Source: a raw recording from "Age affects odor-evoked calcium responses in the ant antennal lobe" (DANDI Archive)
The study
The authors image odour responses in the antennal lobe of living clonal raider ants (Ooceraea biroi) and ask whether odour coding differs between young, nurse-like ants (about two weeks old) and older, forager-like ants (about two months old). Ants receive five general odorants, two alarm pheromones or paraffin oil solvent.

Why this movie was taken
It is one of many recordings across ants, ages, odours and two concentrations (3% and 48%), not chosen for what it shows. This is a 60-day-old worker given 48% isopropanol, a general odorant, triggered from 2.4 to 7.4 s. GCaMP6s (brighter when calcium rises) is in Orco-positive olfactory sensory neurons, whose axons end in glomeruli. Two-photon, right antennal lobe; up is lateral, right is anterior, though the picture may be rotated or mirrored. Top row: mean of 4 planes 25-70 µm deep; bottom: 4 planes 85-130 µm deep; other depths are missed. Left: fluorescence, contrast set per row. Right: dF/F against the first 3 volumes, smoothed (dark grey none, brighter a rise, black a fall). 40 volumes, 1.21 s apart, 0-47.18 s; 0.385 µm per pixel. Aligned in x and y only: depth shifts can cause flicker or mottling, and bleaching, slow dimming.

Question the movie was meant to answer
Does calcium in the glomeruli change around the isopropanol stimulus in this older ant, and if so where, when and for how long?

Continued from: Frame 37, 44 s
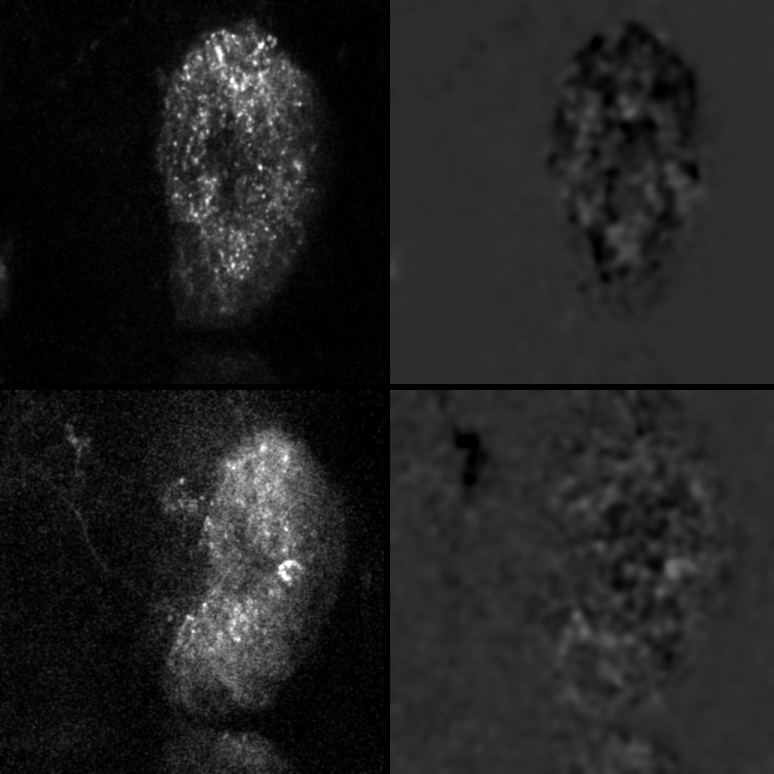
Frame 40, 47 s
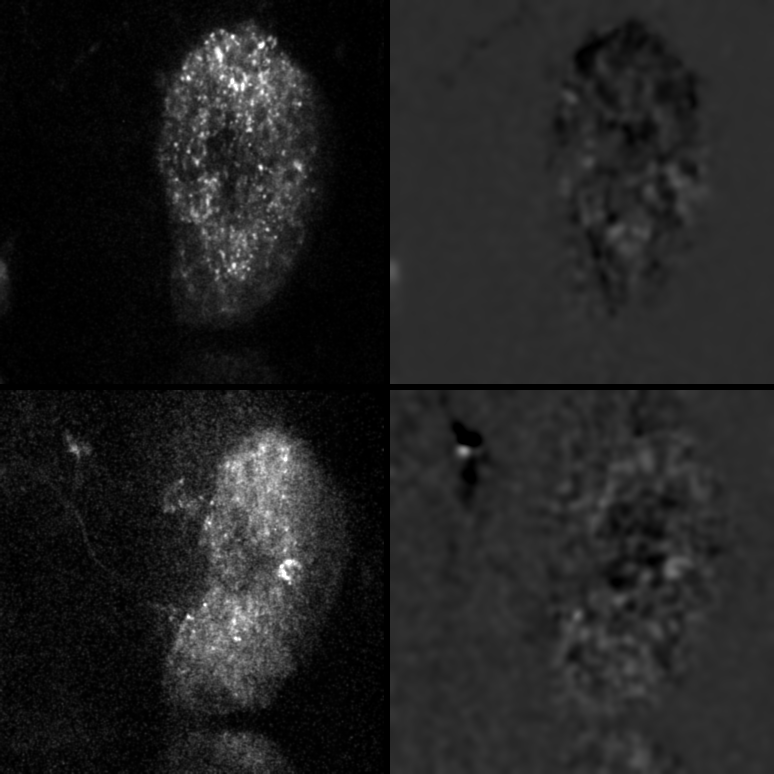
The antennal lobe ends the recording nearly 40 s after isopropanol stopped, with the posterior-lateral shallow site at baseline and no new calcium rise. At 46 s the labelled tip of the posterior process becomes more compact and sits slightly more medially, putting a sharp gain inside its long-standing loss. This resembles the displacement at 13 s, and the shallow mottling likewise returns toward its 15 s pattern, so movement is likelier than a burst of firing. The posterior-medial loop of gain breaks into mottling by 46-47 s. The deep ring stays weakly positive, which could be tonic calcium or a lasting focus offset. The medial shallow patch vanishes at 46 s and is visible again at 47 s, so it still does not follow the odour's timing.

For this worker, then, isopropanol probably drove sensory input to one or a few glomeruli at the posterior-lateral end of the shallow lobe, rising by 5 s, peaking at 8.5 s and fading over the next 10-15 s. Its true size is uncertain because movement overlapped it. Other responses could have been missed at unsampled depths, diluted by averaging planes or hidden by movement, and one trial cannot reveal any effect of age.

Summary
In the ant's antenna, odours open receptor channels containing Orco, and sensory neurons carry spikes to glomeruli in the antennal lobe. GCaMP6s here reports calcium in those axons, and so input to the lobe. Before isopropanol arrived (0-2 s), the terminals already showed bright resting puncta and a deep ring-like profile. During the stimulus (2.4-7.4 s), terminals at the posterior-lateral end of the shallow lobe brightened: flat at 3.6 s, about a third above baseline at 6 s, about 60% at 8.5 s, then 40% at 10-12 s, 20-35% at 13-17 s, and near baseline by 35 s. This is probably an isopropanol response. A medial shallow patch also rose from about 4 s, but broke up at 15 s as the tissue moved and re-formed by 18 s, so it did not follow the odour. The deep ring climbed from before the odour and stayed weakly positive to the end. Near 30 s it split into puncta, then re-formed by 33 s as other deep gains collapsed, showing that the lobe moved through the sampled depths. Modest, mostly lateral shallow losses after 36 s are probably bleaching plus residual displacement.

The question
Probably yes, in one small region. The posterior-lateral shallow terminals rose within about 2.5 s of the trigger, peaked about 1 s after it ended and decayed over 10-15 s. Three things favour calcium. The site was still above 30% at 15 s, when displacement erased the medial patch and the elongated patch beside it. A second isopropanol recording from this ant rose in the same region (up to about 26%), while her propionic acid recording did not. Isopropanol recordings from two other 60-day-old ants showed similar rises in a similar place. Movement makes the amplitude uncertain: shallow gains and losses at 8.5 s largely recurred at 24 and 28-33 s without odour, and the site itself rose again slightly at 30 s. The 5-6% rise of the whole lobe at 7-8 s is not specific, because faint tissue posterior to it rose proportionally more. The medial patch and deep ring do not follow the odour. Other responses could be hidden, and one trial says nothing about age.

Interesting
1. The deep ring stands out in most volumes, about 9 µm across, with a bright rim and dark centre. It may be a glomerulus whose sensory axons end mainly in its outer shell, with high indicator or resting calcium. I am moderately confident of the glomerulus, unsure of the cause. Fine depth stacks with a calcium-independent marker, plus synaptic staining, would test this.

2. A branched cluster and a long, thin process lie posterior to the deep lobe. They could be sensory axons outside the usual glomeruli, or autofluorescent trachea. My confidence in either is low. Orco and GFP antibody staining, and imaging unlabelled siblings, would separate these; antennal tracing would test sensory origin.

3. The posterior-lateral response looks the size of one or two glomeruli (about 6 by 11 µm at its peak), with a possible second site near the lateral tip. A narrowly tuned receptor may carry much of the isopropanol signal, though unsampled planes could hold more. I am fairly confident of the region, less of the number of glomeruli. Repeated trials with solvent controls, all depths and motion-corrected volumes would settle it.

